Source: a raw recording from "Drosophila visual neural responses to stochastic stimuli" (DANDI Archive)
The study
The authors alter ion channel expression in single cell types of the fly motion-detection circuit and ask how the timing of excitatory and inhibitory inputs relates to the speed tuning of motion detection. Direction-selective T4 cells (light edges) receive excitation from Mi1 and Tm3 and inhibition from Mi4 and CT1.

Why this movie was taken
It is one of many recordings collected to measure visual responses of individual cell types with and without manipulation; it was not chosen for what it shows and may be uneventful. It shows Tm3 neurons in the optic lobe of a living female Drosophila, with the bacterial sodium channel NaChBac expressed in Tm3. Other flies in the set include controls and slowpoke RNAi. One panel: two-photon GCaMP6f fluorescence (930 nm), brighter when calcium rises. Excerpt of raw frames 7603-8382 of 11577, 4 averaged per frame, about 0.31 s apart, 0 to 59.69 s, assuming 13 Hz (the series header says 3 Hz, taken to be an error). Averaging hides faster changes. Visual stimuli were used, but their content and timing in this clip are not stored. Stripes or uniform flicker are probably stray stimulus light. Frames appear already motion-corrected, which can leave black margins and jumps; bleaching is uncorrected. Contrast is fixed; no scale; orientation may be rotated or mirrored.

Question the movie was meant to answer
How does calcium in NaChBac-expressing Tm3 neurons vary over time during a visual stimulus session, and where in the field?

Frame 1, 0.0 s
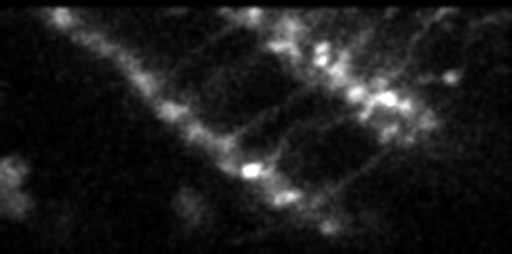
Tm3 neurons carry light-increment signals inward through the medulla, each pooling L1 input from several neighbouring columns (PMC4496578), and are one of the main excitatory inputs to T4 motion detectors. From other work, the lamina cell L1 releases glutamate and Tm3 calcium rises with brightening; the sign inversion is shared among several glutamatergic and GABAergic synapses (PMC6845231). Calcium then enters Tm3 terminals and drives release, probably of acetylcholine, onto T4 dendrites in layer M10 (PMC5435463). These cells mostly signal with graded voltage. NaChBac adds a slowly inactivating, voltage-gated sodium current that could amplify or prolong depolarisation, or make it regenerative, and so alter the timing of T4's excitation.

Arbors of many neighbouring Tm3 cells line up here into two parallel layers joined by thin neurites crossing between them. The broader, clumpy layer, with fine processes continuing beyond it, is probably the M5 arbors; the narrower one is probably the M9/M10 terminals. The faint rounded patches beyond it may be lobula terminals or cell bodies.

Calcium signal is uneven at this moment: one terminal-layer swelling far outshines its neighbours, several M5-like swellings are bright, and the connecting neurites are dim. The bright swelling may belong to a cell in a high-calcium state, but a single frame cannot separate this from higher GCaMP6f expression or denser membrane.

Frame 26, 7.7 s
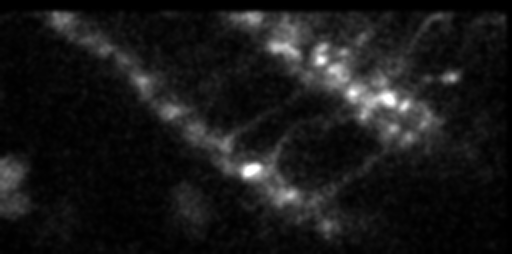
Tm3 terminals are losing signal from the first seconds: the layer leading away from the outstanding swelling drops by about 30% in 7.7 s, smoothly and in all its swellings together. The M5-like arbors fall less, by about 7 to 17%, so calcium is probably sinking from a raised level mainly in the output compartment that faces T4. The patches beyond the terminal layer do not dim, which argues against a general loss of brightness.

No transient rides on this slope, and no wave spreads along either layer. The outstanding terminal swelling and the brightest M5-like swellings keep their places; they saturate the display, so their own fall is underestimated. Because GCaMP6f signals fall within about a second once calcium is cleared, a single burst cannot explain a decline this slow. Calcium would have to be winding down gradually, for example as a lasting depolarisation fades, although bleaching or a focus change could add to it.

NaChBac is therefore not producing obvious rising calcium surges here; what came before the clip is unknown.

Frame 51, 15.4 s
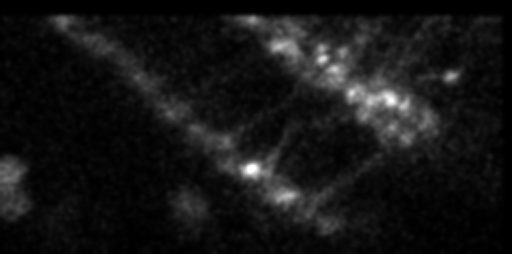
Tm3 terminal calcium keeps falling rather than holding steady: the terminal layer leading away from the outstanding swelling is near 53% of its starting signal by 15.4 s, while the M5-like arbors keep roughly 75 to 85%. The fall is smooth, without a transient in any arbor or a front moving along either layer.

The dimming boutons keep their places and their relative brightness; allowing for their lower signal, the beaded pattern has not merged. That is what a fall shared by all of these terminals should look like, and it makes focus drift a weaker explanation. The patches beyond the layer are slightly brighter than at the start, so uniform bleaching also fits poorly.

Terminals and arbors losing different fractions makes sense if terminals were holding more of their signal as calcium. In a control fly of this set, terminals likewise dim to about a fifth of their active signal when the cells go quiet, while M5-like arbors change little. The lasting bright swelling still fits denser membrane or more indicator at least as well as held calcium.

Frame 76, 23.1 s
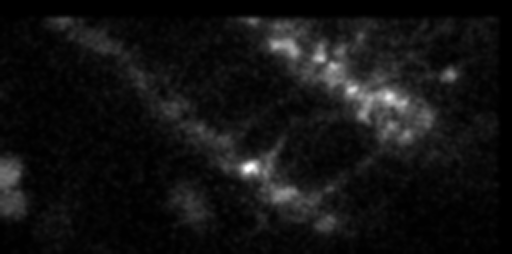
Tm3 terminals continue down the same smooth slope, reaching about 36% of their starting signal by 23.1 s in the stretch leading away from the outstanding swelling. The M5-like arbors also decline, to roughly 65 to 80%, with their brightest swellings still in much the same order. Flicker from sample to sample is not shared across arbors and has no persistence from one sample to the next, so it is probably photon noise rather than calcium events.

The outstanding terminal swelling and its neighbour on the other side hold about 70% of their starting signal. Neighbouring terminals in one layer are therefore falling at different rates, perhaps because calcium clears more slowly in these boutons, or because more of their signal comes from dense membrane. The patches beyond the layer remain as bright as at the start.

NaChBac's slowly inactivating current is thus not switching these cells on and off over seconds. A slow release from an already raised level fits better, but the frames do not show what raised it.

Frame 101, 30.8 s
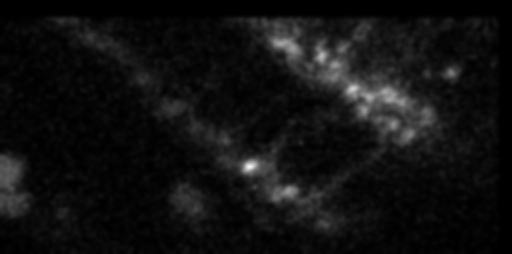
Tm3 calcium signal is still falling, and the slope is becoming shallower: by 30.8 s the terminals leading away from the outstanding swelling are near 28% of their starting signal and the M5-like arbors near 55 to 75%. No arbor shows a rise and decay.

The M5-like arbors do not all decline alike. The cluster that led until 23 s has now dropped behind a neighbouring swelling, so these arbors are losing signal at different rates. Their places and outlines persist, which suggests unequal calcium levels or indicator content more than a new slice of tissue.

Connecting neurites follow their own terminals. The two that end near the outstanding swelling and farther along the layer still carry well over half of their signal, whereas a neurite reaching the dim terminals has lost about three quarters of it. A shared fall in both parts of the same cells fits calcium dropping along these neurites, not only in the boutons.

The outstanding swelling has dimmed to about 60% but still outshines its neighbours. Whether NaChBac had raised these cells' calcium cannot be told from this fly alone.

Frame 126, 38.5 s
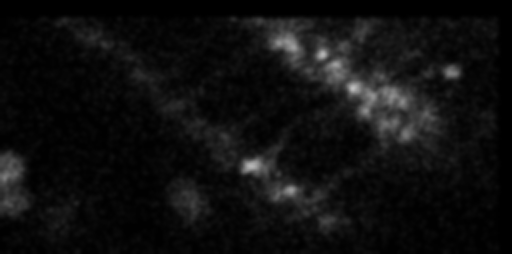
Tm3 terminals sink further, to about 22% of their starting signal in the stretch leading away from the outstanding swelling, as the decline flattens. The M5-like arbors lose only a few percent more, so the two compartments of these cells keep drawing apart. No arbor rises and decays, and nothing spreads along either layer.

The outstanding terminal swelling joins the fall: it drops from about 60 to 52% of its starting signal between 30.8 and 38.5 s. Its outline varies from sample to sample as the signal weakens, but the loss is steady, so lower calcium in that bouton is a fair reading.

The curved and straighter connecting neurites both dim slowly and do not alternate beyond noise. The patches beyond the terminals stay close to their starting brightness, so whatever lowers the medulla signal still spares them.

NaChBac yields no visible seconds-long surges. Other flies in this set, with or without NaChBac, show repeated rises of several seconds at the same averaging, so responses of that size are absent here rather than hidden.

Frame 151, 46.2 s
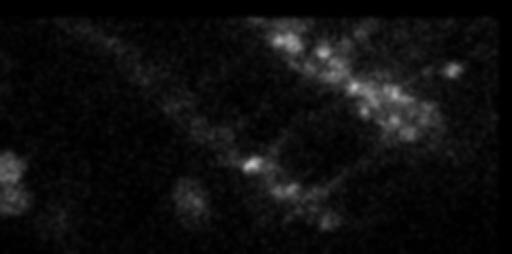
Tm3 terminals approach a floor: the stretch leading away from the outstanding swelling reaches about 19% of its starting signal by 46.2 s, only a little below 38.5 s. The M5-like arbors also flatten, at roughly 50 to 70%. Such levelling is what a return to resting calcium would look like, though depletion of a bleachable fraction could give the same curve.

The outstanding terminal swelling has not recovered. It continues down, from about 52 to 45% of its starting signal, and brief compact appearances are sample noise on that slope. The next swelling along the layer falls with it, so these two boutons are declining later and more slowly than the rest of the terminals.

The M5-like swellings keep their places, and the same swelling still leads. No arbor shows a rise and decay, and nothing spreads along either layer. Apparent splitting and merging of small swellings does not change their summed signal, so it carries no sign of calcium activity.

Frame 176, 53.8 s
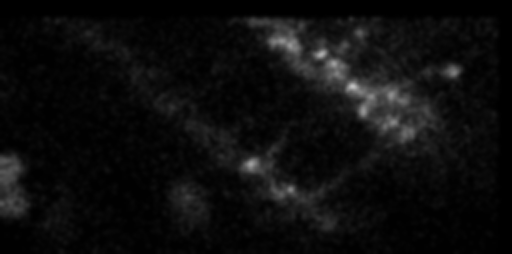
Tm3 calcium signal has nearly levelled out: the terminals leading away from the outstanding swelling fall only from about 19 to 17% of their starting signal, and the M5-like arbors change by a few percent. No arbor rises and decays, so the cells look quiet, without responses riding on their lower level.

The outstanding terminal swelling and its neighbour continue down, to about 40 and 46% of their starting signal. They still lag the rest of the layer, which suggests slower clearance in those boutons or a larger fraction of signal that does not depend on calcium. The curved neurite reaching them dims slowly too, with no brightening that would mark depolarisation travelling inward.

Both patches beyond the terminals now begin to dim, each by several percent since 46.2 s. They start falling only as the medulla arbors flatten, so they do not share the time course of those arbors. They are probably not terminals of the same active cells; a small late movement of the tissue could explain their dimming.

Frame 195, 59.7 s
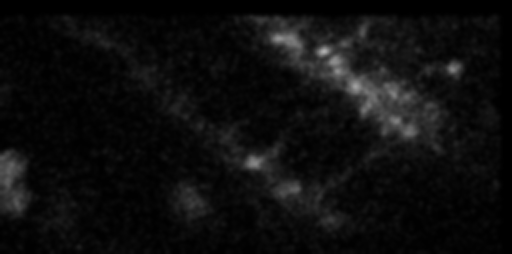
Tm3 cells end the minute in a low, quiet state: the M5-like arbors have almost stopped changing, while the terminal layer is still falling slightly, at about 16% of its starting signal. No arbor rises and decays, and nothing spreads along either layer.

The outstanding terminal swelling ends near 37% of its starting signal, still the brightest point in its layer. The curved neurite varies only within noise, and its ends do not brighten, so no depolarisation is seen travelling inward. Both patches beyond the terminals keep dimming slightly.

Over the whole clip, the main event is a smooth fall of about 84% in most terminals and 35 to 53% in the M5-like arbors, with boutons keeping their places. This most resembles calcium draining from a raised state over tens of seconds. In a control fly and another NaChBac fly, signal falls within seconds, so this decline is unusual. Without stimulus timing, its cause, and any part played by NaChBac, cannot be assigned.

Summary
Tm3 neurons carry light-increment signals from the outer to the inner medulla. From other work, they inherit ON signals from L1 through several inhibitory synapses (PMC6845231), and their terminals release transmitter, probably acetylcholine, onto T4 dendrites in M10 (PMC5435463). NaChBac adds a slowly inactivating sodium current that can prolong depolarisation, but in Kenyon cells it lowered excitability (PMC12487611).

Over the minute, Tm3 signal fell smoothly from a high to a low state. Most of the probable terminal layer lost about 84%, with a time constant near 18 s; one outstanding swelling lost about 63%, and the M5-like arbors 35 to 53%. Neurites reaching the dimmest terminals fell with them. The patches beyond the terminals did not dim until about 46 s and then lost only 10 to 20%. Boutons kept their places and relative pattern, so focus drift is unlikely to be the main cause. No arbor rose and decayed, and no front crossed either layer. The M5-like cluster that led at 0 s was overtaken by about 31 s.

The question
The movie answers this well for slow change. In time, signal declined throughout and flattened after about 40 s. In space, the fall was deepest in the terminal layer, smaller and later in the outstanding swelling and its neighbour, and mildest in the M5-like arbors; compare 0, 15.4, 30.8, 46.2 and 59.7 s. Falling calcium is the likeliest reading. In a control fly of this set, terminals fall to about 22% of their active signal when quiet while M5-like arbors keep about 84%, a similar pattern. Bleaching is less likely, because the loss is so unequal and the clip starts about ten minutes into the recording, if imaging was continuous. The frames cannot exclude bleaching or declining cell health.

Four other flies imaged and averaged the same way, two of them with NaChBac, show repeated rises lasting seconds. None of that size occurs here, though smaller or faster responses could be missed. Stimulus timing is unknown, so this may be a pause in stimulation or a loss of response, and no effect of NaChBac can be judged.

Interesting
1. Terminals lose far more signal than M5-like arbors of the same layer of cells. Calcium may have been raised mostly at T4-facing outputs, perhaps because more calcium channels sit there. Confidence is moderate. A calcium-insensitive red marker and z-stacks would test this.

2. The fall takes tens of seconds, whereas signal in a control fly and another NaChBac fly drops within seconds. A lasting NaChBac-supported depolarisation that slowly faded is possible, but so are slow clearance after a large calcium load, recovery after a long stimulus, or failing health; confidence in any one is low. The earlier part of this recording, stimulus records and voltage imaging would separate them.

3. The outstanding swelling and its neighbour fall later and less than the rest of the terminals. Slower clearance or a larger calcium-independent signal could explain this; display saturation also hid part of the swelling's early fall. Unclipped raw data and a red reference marker would decide.

